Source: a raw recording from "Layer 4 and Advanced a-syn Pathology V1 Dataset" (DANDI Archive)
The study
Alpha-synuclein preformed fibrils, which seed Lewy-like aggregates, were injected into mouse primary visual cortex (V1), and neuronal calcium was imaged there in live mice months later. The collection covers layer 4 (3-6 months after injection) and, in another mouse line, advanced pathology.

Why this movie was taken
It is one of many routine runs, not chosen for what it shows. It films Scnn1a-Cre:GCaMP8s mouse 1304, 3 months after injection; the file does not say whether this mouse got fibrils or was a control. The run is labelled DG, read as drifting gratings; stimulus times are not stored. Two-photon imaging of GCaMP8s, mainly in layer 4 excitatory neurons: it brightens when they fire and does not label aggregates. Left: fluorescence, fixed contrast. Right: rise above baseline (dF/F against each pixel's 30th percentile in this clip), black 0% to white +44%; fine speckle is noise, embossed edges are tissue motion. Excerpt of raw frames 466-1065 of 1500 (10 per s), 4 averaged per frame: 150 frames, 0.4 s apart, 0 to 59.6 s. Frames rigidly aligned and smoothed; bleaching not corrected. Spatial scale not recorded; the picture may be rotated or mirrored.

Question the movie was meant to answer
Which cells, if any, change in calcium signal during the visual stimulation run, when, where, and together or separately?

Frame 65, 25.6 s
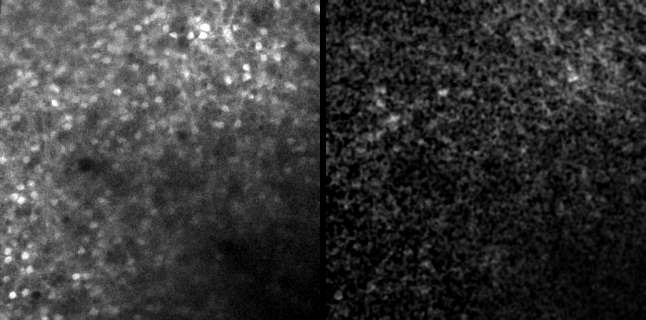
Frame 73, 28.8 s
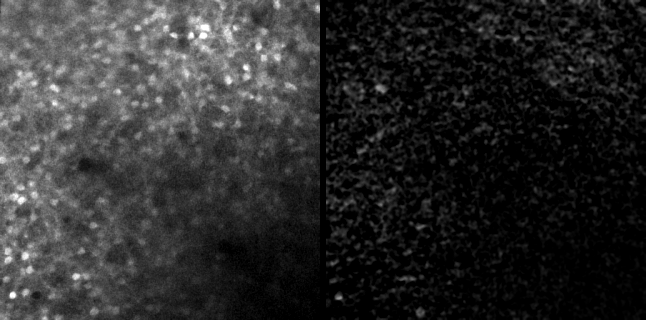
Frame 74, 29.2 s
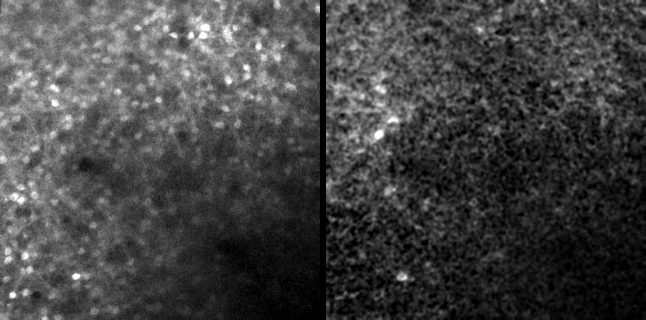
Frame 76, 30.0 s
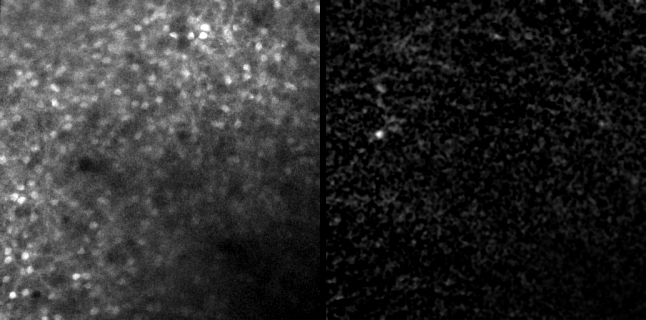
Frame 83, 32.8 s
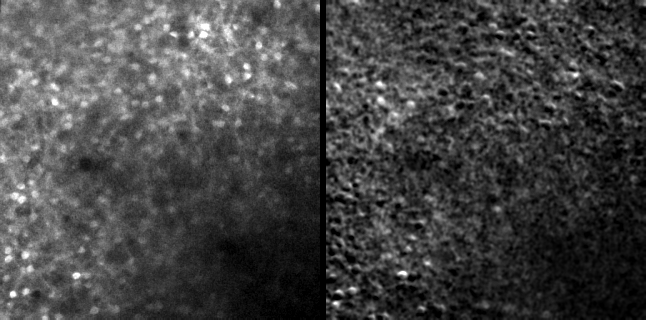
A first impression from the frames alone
A site that fires as shared activity falls, and skips some cycles. The notes place its rises at 22.8, 26.8, 34.8, 42.4, 46.8, 54.8 and 58.8 s, each as the diffuse signal falls. The gaps are close to 4 or 8 s, so it keeps the phase but omits cycles. An off response or release from inhibition would explain the phase. Omission would fit dependence on which grating just ended, or on which blank follows. The frames support the timing; the mechanism is a guess.

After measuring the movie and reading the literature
Two neighbouring cells fire late each visual cycle
In a mouse's visual cortex, a tiny site brightens about one second after most of its surroundings in 13 of 15 four-second cycles, as a cell that responds when a picture goes off might, and the cycles it seemed to skip were mostly weaker events that were missed or events of an adjacent cell.

The first reader saw a small site at the top of the dense patch that lit up as the shared signal fell, and thought it kept the beat but missed cycles. The first half stands; the second mostly does not.

The site is real. Its fluorescence, with or without local background removed, rises about 2.0 s into each 4 s fold, peaks at 2.4-2.8 s and is gone by the next cycle. The whole field also runs at 4 s but rises near 0.4 s and peaks at 1.2-1.6 s. Of 224 periodic soma-like regions, 207 share the field's phase and three are as late as this. Displacement and sharpness explain 9% of the trace, and the rhythm survives their removal.

Measured cycle by cycle, the site fires in 13 of 15 cycles and fails clearly only near 50.8 and 58.8 s. The listed 58.8 s event belongs to a neighbour 8-11 pixels to the left. The neighbour has the same phase, but the sizes of their responses are nearly unrelated (r=0.13). The apparent 4 and 8 s gaps therefore mix missed weaker events with two sources.

An OFF or rebound response is the most natural explanation, but its deciding tests cannot be run: stimulus times, durations and directions are not stored. A delay of about 1.7 s from grating onset, or a reversed labelling of grating and blank, stays possible. The size of the site's response does not follow the shared signal's peak or drop in the same cycle, so release from shared activity is a guess. Dependence on the preceding grating is untested.

Similar late sites repeat reliably in two of four other grating movies, with none at control frequencies. A third, from mouse 1095, also gave sites at control frequencies and is not counted; the 6-month movie of this mouse gave none. The spontaneous run gave none that held in both halves at 4 s, though a few isolated sites passed at control frequencies. Four-frame averaging limits timing to 0.4 s but would not create a localised 4 s rhythm; the excerpt limits the sample to 15 cycles.

The record contains no results and no paper was found. Late activity after grating flashes (PMC4537103) and clustered OFF cells (PMC9072422) in mouse V1 are already described. What is left is an example in one movie. Nothing connects it with alpha-synuclein, because the injection group is not given.

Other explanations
1. Delayed response timed from grating onset, such as a receptive field reached late or a slow build-up (about 18%). For: fixed timing cannot exclude it. Against: near baseline until 1.6 s, then a rise within 1-2 frames.
2. Reversed assignment: the site follows grating onset and the diffuse rise is the blank response (about 10%). Against: 207 of 224 periodic regions share the diffuse phase, and about 90% of layer 4 cells responded to gratings in PMC7092962. Not excluded.
3. Motion, focus or subtraction artefact (about 3%). Against: checks. This refutation condition of the first reader is not met; the other, locking to onset whatever the duration, is untestable.
4. Post-inhibitory rebound or disinhibition: a sub-mechanism of the main reading, untested.
5. Direction-dependent omission: not supported as omission (13 of 15 cycles for each source). Graded size could still depend on direction, untested.
6. Alpha-synuclein effect: injection status unknown, nothing supports it.

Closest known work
Nearest: PMC4537103 (opened by passages). Grating flashes in awake mouse V1 evoke an early response and a late reactivation starting hundreds of ms later and lasting about 2 s. Same: activity in the blank after a grating. Differs: 0.05 s flashes, whole-cell recording and Fura-2 in layer 2/3. Left as new: only an example in Scnn1a-Cre:GCaMP8s cells, with two adjacent sources, in a run labelled drifting gratings.
PMC9072422 (opened by passages): ON and OFF neurons cluster in mouse V1. Same: OFF cells and local clustering. Differs: luminance ON/OFF receptive fields, no after-grating timing.
PMC7092962 (opened by passages): about 90% of layer 4 cells respond to drifting gratings. Differs: no OFF response in the passages returned.
PMC5519560 (opened by passages): layer 2/3 neuropil is reliably grating-modulated (abstract). Differs: no offset cells in the passages returned.
PMC6971207 (opened by passages): V1 excitatory calcium imaging with gratings; no offset result in the passages returned.
PMC8643497 (abstract only): alpha-synuclein cortex after striatal seeding; its abstract does not describe grating-offset cells.

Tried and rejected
Motion, sharpness and field regression did not remove the rhythm. Additive screen leak not supported. No fixed direction order from population correlations. No link between site size and field peak or drop. The other 1304 fields could not be matched. NMF merged the two sources, so their separation rests on images and tight-disc traces. Cycle-jitter p-values ignore selection of the sites, so control frequencies were used instead. That control removed 1095 from the repeats; two further late sites in 1085 vanished without subtraction.

